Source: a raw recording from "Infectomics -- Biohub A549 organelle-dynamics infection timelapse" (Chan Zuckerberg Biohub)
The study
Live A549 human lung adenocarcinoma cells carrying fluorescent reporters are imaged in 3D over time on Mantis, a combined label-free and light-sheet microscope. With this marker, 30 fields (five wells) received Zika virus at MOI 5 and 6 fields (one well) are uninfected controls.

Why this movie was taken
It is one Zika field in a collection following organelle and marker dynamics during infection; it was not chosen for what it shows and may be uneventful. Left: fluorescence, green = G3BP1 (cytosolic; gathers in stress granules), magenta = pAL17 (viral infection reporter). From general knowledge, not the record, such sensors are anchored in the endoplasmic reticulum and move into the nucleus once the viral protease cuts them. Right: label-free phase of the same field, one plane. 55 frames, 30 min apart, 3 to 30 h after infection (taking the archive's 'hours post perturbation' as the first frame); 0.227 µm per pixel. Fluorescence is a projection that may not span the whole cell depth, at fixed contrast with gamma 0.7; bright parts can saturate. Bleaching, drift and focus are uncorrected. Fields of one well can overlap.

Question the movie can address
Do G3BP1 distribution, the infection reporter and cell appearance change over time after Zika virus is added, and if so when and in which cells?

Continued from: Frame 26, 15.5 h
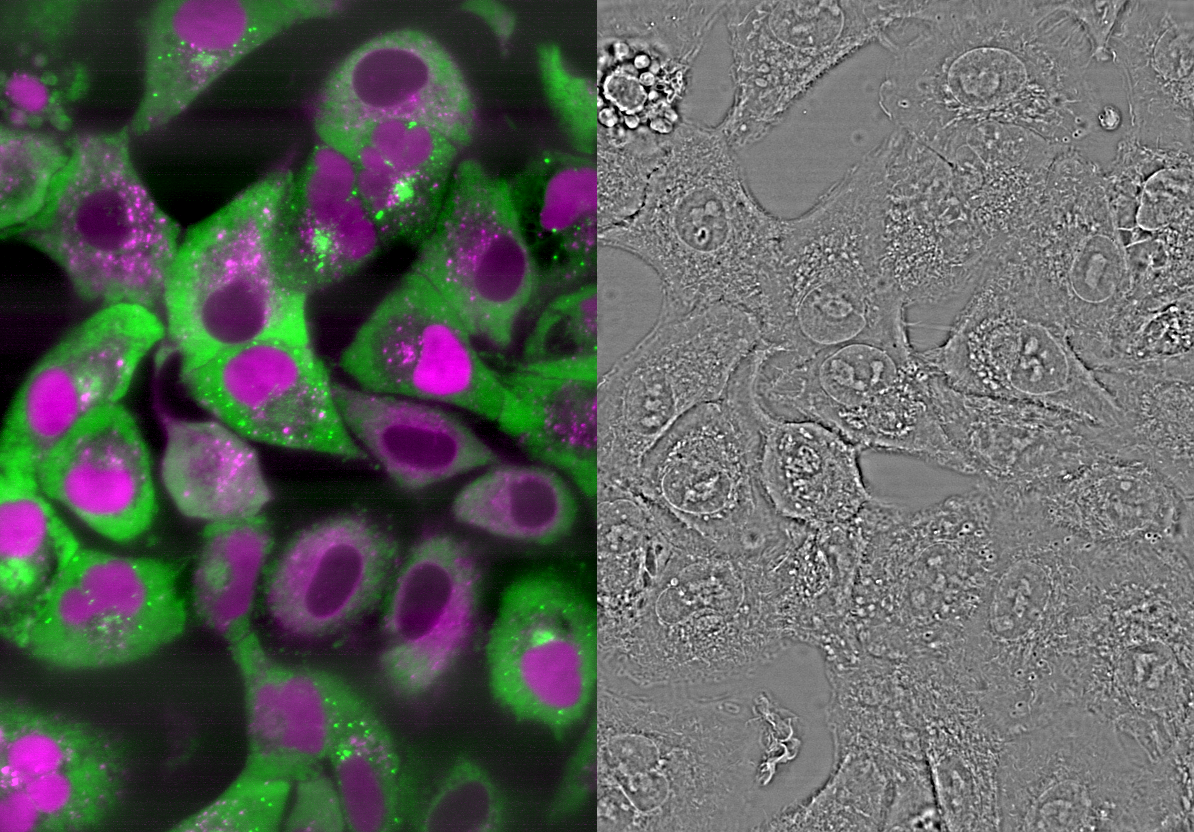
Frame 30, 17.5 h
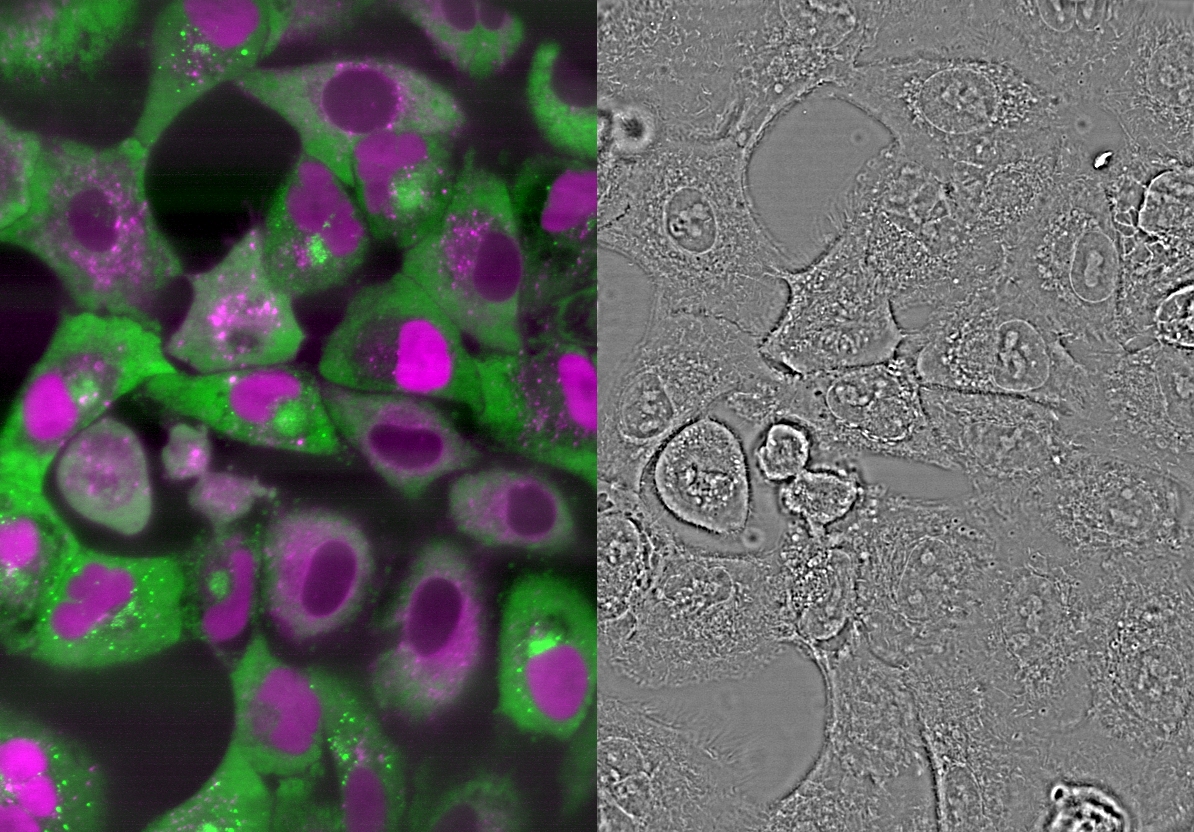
A wave of mitosis runs through these A549 cells, including infected ones. The spindle cell below the lower G3BP1-rich cell rounds into a smooth sphere with a chromosome plate by 16 to 16.5 h, and at 17.5 h is two small, closely apposed bodies, most simply newborn daughters. A neighbouring pAL17-positive cell of the packed group loses its nuclear outline from 17 h, and the upper G3BP1-rich cell does so by 17.5 h. So protease activity does not block mitotic entry, and loss of nuclear pAL17 is not by itself a death signal.

The apoptotic cell breaks up and detaches by about 17 h.

Vacuolation proves reversible in one cell. In the packed-group cell at the near edge, clear space widens around the nucleus and G3BP1 patch until 17 h, leaving a thin G3BP1-filled rim, then largely refills by 17.5 h; as it does, the dense patch loosens and foci appear in the rim. In the strongly pAL17-positive cell at the opposite edge, the septate spaces persist.

In the lower G3BP1-rich cell, foci fade while its juxtanuclear patch returns, suggesting exchange between pools. The cell with the lobed nucleus beside the lower gap instead gains foci.

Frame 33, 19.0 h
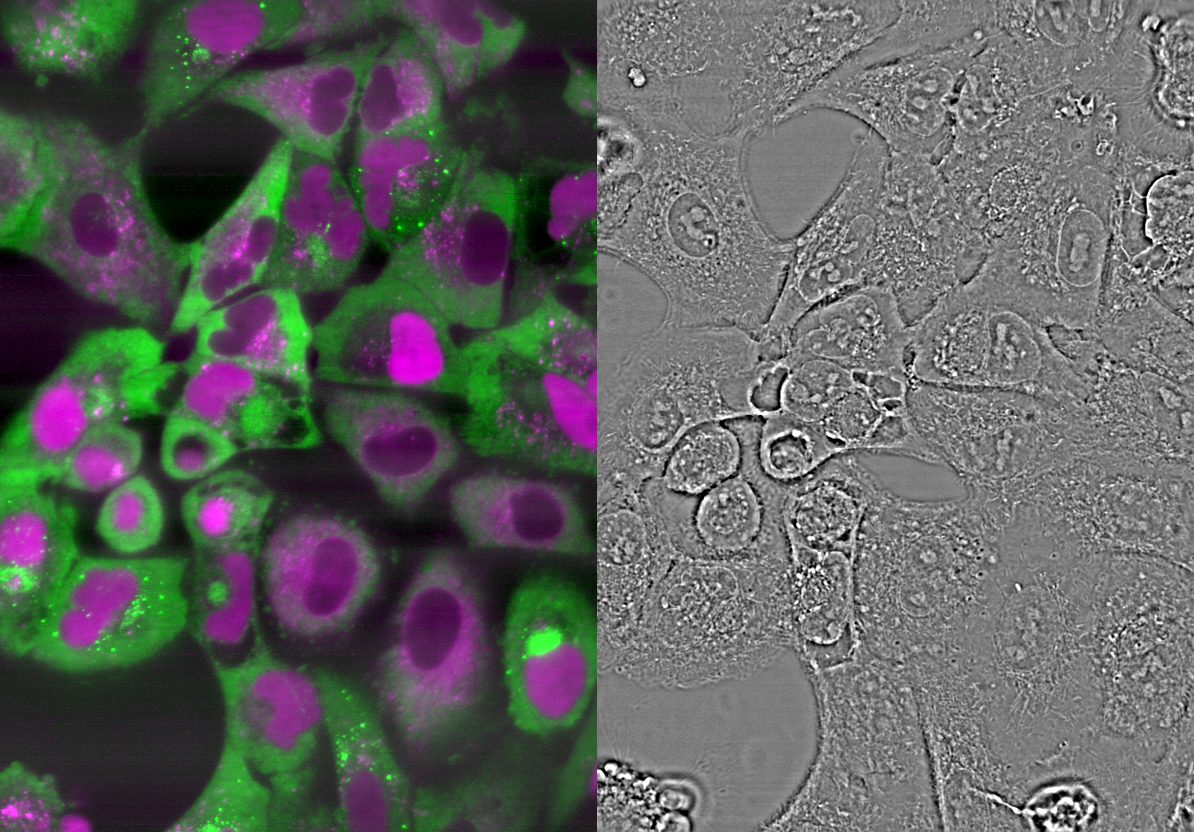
Mitosis is completing across the field, and the newborn cells re-establish the reporter state of their mothers, so infection status appears to pass through division. The pair below the lower G3BP1-rich cell and the daughters of its rounded neighbour, which divided by 18.5 h, regain nuclear pAL17, most strongly in the first pair's lower cell. The upper G3BP1-rich cell and the pale cell near the top also divide, but their daughters rebuild dim nuclei. Rebuilt envelopes and import of already cleaved reporter would explain this contrast without new protease.

The lower G3BP1-rich cell shows clear spaces crossed by G3BP1-filled strands from 18.5 h. These may be vacuoles, which Zika can induce elsewhere, or gaps left by retraction. Its patch rounds up while foci stay sparse; a pAL17-positive packed cell instead loses its patch and gains foci by 19 h, again suggesting exchange. The bright cell near the opposite edge condenses its patch into a dense body.

The strongly pAL17-positive cell at the lower left collapses into refractile blebs between 18.5 and 19 h, probably dying.

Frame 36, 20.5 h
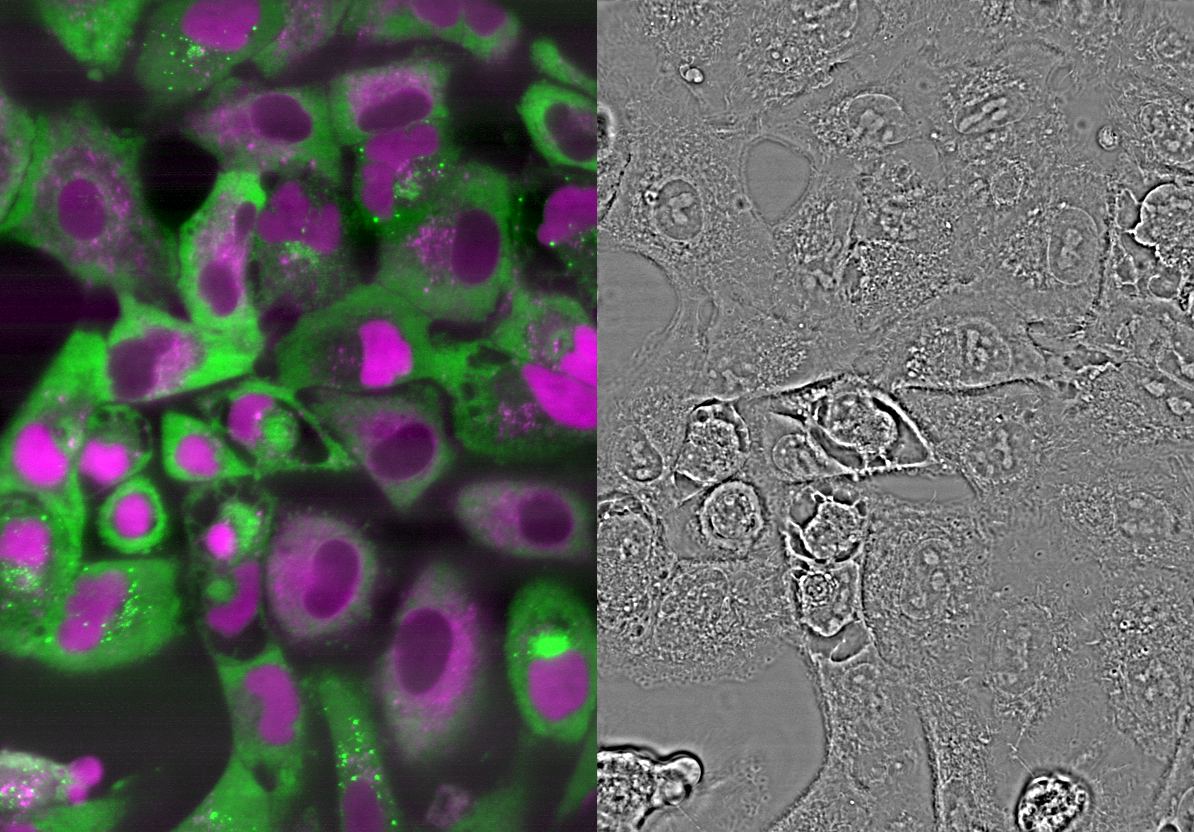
Large fluid-filled vacuoles are probably taking over the cytoplasm of some infected cells. In the lower G3BP1-rich cell, the clear spaces enlarge until, by 20.5 h, the pAL17-positive nucleus and rounded G3BP1 patch form a central island, joined by thin strands to a rim that stays stretched. Similar clear spaces surround the nucleus of the upper cell in the narrow pair below from 19.5 h, and appear in a daughter of the rounded cell by 20.5 h. Repetition in strongly pAL17-positive cells favours vacuolation, which Zika induces elsewhere from ER membranes, over simple retraction; without a membrane marker, some spaces could still be gaps between cells.

The dim-nucleus daughters of the upper G3BP1-rich cell instead spread and migrate without such spaces. Several newborn pAL17-positive nuclei keep brightening, so re-import alone may not suffice and cleavage probably continues. The small triangular daughter loses its clear space by 20.5 h, so some of these spaces are reversible. The collapsed lower-left cell remains blebbed, supporting death.

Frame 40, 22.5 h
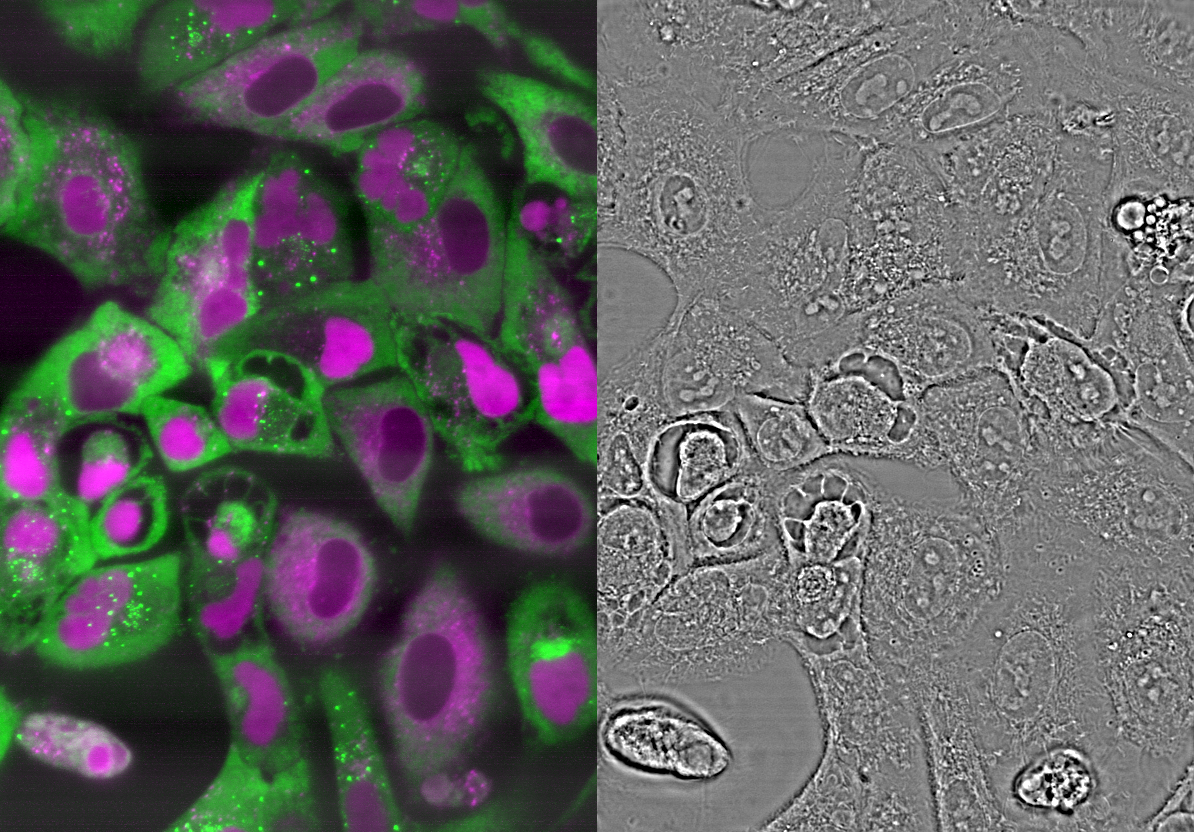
Large vacuoles are becoming a defining feature of strongly infected cells. In two small pAL17-positive cells beside the triangular daughter, clear space widens from 21 h around the nucleus, leaving a G3BP1-filled rim. In the narrow pair's upper cell, thin G3BP1 septa divide the space into lobes. These enclosing rims and septa favour intracellular vacuoles over gaps. ER is a plausible source, as ER-derived vacuoles precede a paraptosis-like death in other Zika-infected cells (PMC6971992), but unproven without a membrane marker.

In the lower G3BP1-rich cell, the rounded patch loosens from 21 h and gives way to discrete foci by 22 h, further supporting exchange between G3BP1 pools, while its clear spaces become rounder. The narrow pair's lower cell also loses its patch.

The strongly pAL17-positive cell at the opposite edge, which has carried septate vacuoles since about 15.5 h, abruptly becomes refractile blebs between 21.5 and 22 h, with compact nuclear fragments by 22.5 h, suggesting apoptosis. Vacuolation can thus precede death by about six hours, and other vacuolated cells survive.

Protease onset remains staggered. From 20.5 to 22.5 h, nuclear pAL17 rises from level with the cytoplasm to about 1.5 times it in the large spread cell above the packed group and in a daughter of the upper G3BP1-rich cell, although that daughter's mother had divided with a dim nucleus.

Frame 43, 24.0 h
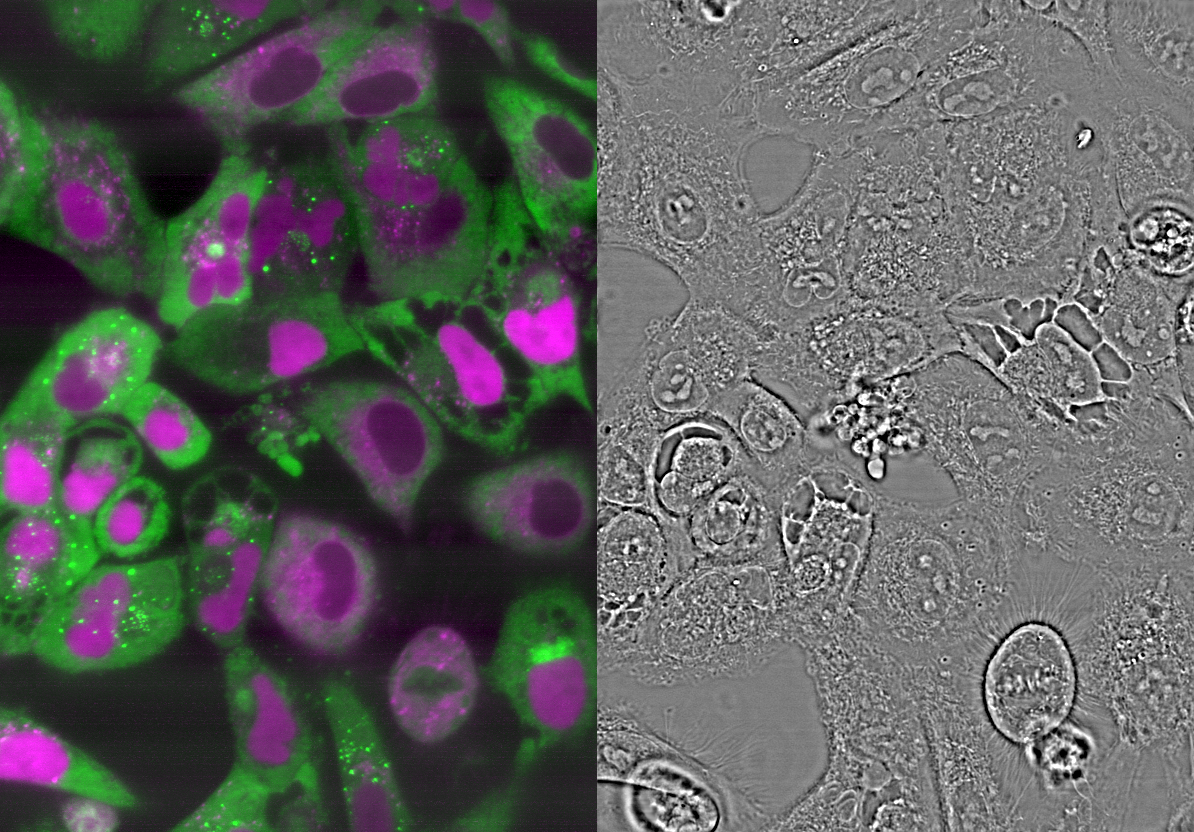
Vacuolation now ends in death for the lower G3BP1-rich cell. It still has a pAL17-positive nucleus, G3BP1 foci and a crescent-shaped clear space at 23.5 h, but by 24 h it is a cluster of refractile blebs holding some G3BP1, with almost no nuclear pAL17. Losing the soluble reporter so abruptly suggests membrane rupture, perhaps lytic death or late apoptosis, unlike the reporter-retaining fragments of the earlier dying cell.

Vacuolation is not a one-way path. In the strongly pAL17-positive cell near the opposite edge, the spaces widen and G3BP1 strands separate them, whereas in the two small cells beside the triangular daughter they narrow.

The two daughters of the upper G3BP1-rich cell, born with dim nuclei, now reorganize G3BP1 soon after their nuclear pAL17 rose. The narrow upper daughter shows peripheral foci at 23 to 23.5 h, then mostly loses them as a dense round body forms between its nuclear lobes; its sister gains foci by 24 h. This repeats the order seen earlier, reporter cleavage first and G3BP1 condensation after.

A dim-nucleus cell reaches metaphase by 24 h, rounded and anchored by retraction fibres, so weakly infected or uninfected cells still cycle.

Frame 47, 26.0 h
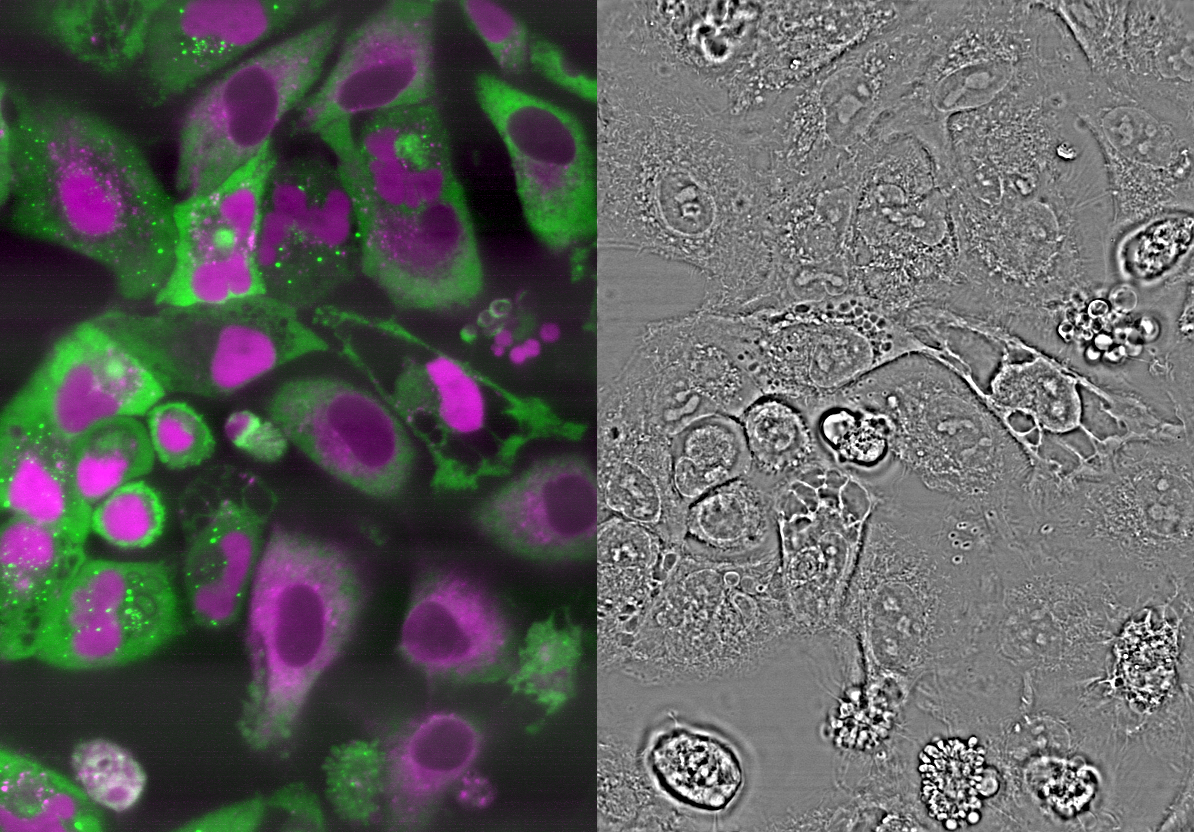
Cell death now accelerates, taking distinct forms. Three moderately pAL17-positive cells in the lower part of the field die in succession, at about 25, 25.5 and 26 h. Each collapses into refractile blebs that keep some G3BP1 but little or no nuclear pAL17, like the lower G3BP1-rich cell, which suggests membrane permeabilization, though the death pathway is unproven. One had a strong juxtanuclear G3BP1 patch; another, the narrow bottom cell, had carried foci since 10.5 h, so neither arrangement prevents death, and foci can precede it by some 15 h. By contrast, the strongly positive neighbour of the vacuolated cell shrinks by 25 h and breaks into pAL17-retaining bodies by 26 h, fitting apoptosis. The narrow pair's upper cell differs again: its small bright nucleus fades from sight by 24.5 h while its septa and rim stay standing.

The heavily vacuolated cell survives as septa between its clear spaces disappear, probably through vacuole fusion, although its edges also retract. The positive cell beside it gains small perinuclear vacuoles, perhaps an earlier stage. The small cells beside the packed group instead lose their clear spaces and round up.

In the large spread cell above the packed group, G3BP1 foci appear within one interval at 26 h, about four hours after its nuclear pAL17 rose.

The metaphase cell divides by 24.5 h, and its dim-nucleus daughters spread, so the deaths are selective for pAL17-positive cells.

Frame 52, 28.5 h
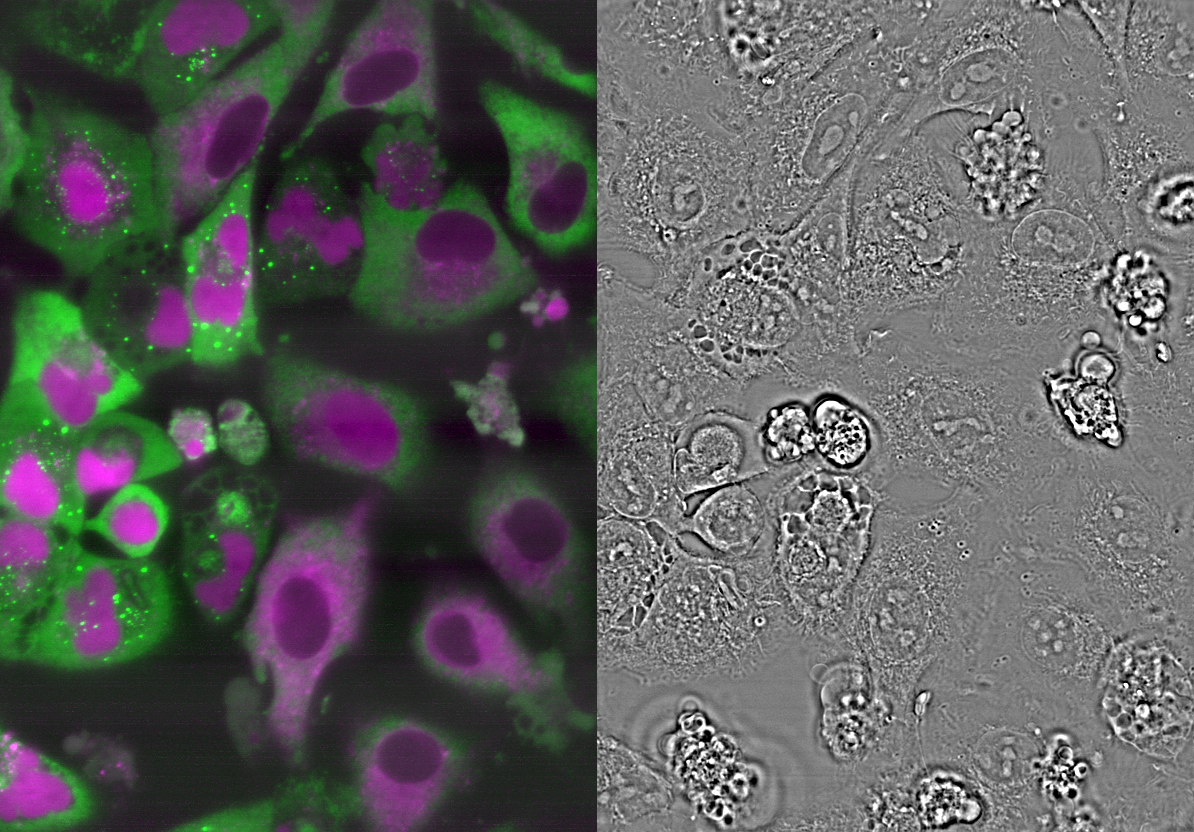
Strongly infected cells keep dying, while protease activity probably starts in a fresh one. The heavily vacuolated cell collapses within one interval, by 26.5 h, losing its nuclear pAL17 and leaving blebs and G3BP1-lined rings, which suggests rupture after extreme vacuolation. Its neighbour, whose small perinuclear vacuoles looked like an earlier stage, now has a honeycomb of larger ones, supporting that progression. One small rounded cell beside the packed group fragments by 27.5 h but keeps compact pAL17, fitting apoptosis.

G3BP1 pools also exchange again. In the narrow G3BP1-rich cell, the dense body between the nuclear lobes fades from 26.5 h and foci fill the cytoplasm by 28.5 h. The lobed-nucleus cell above the spreading dim-nucleus cell loses its patch by 27 h, then blebs and dims at 28.5 h, probably dying.

In the central spread cell, nuclear pAL17 climbs steadily without foci or vacuoles, so reporter cleavage again precedes visible damage. Delayed replication or secondary infection could explain its late onset.

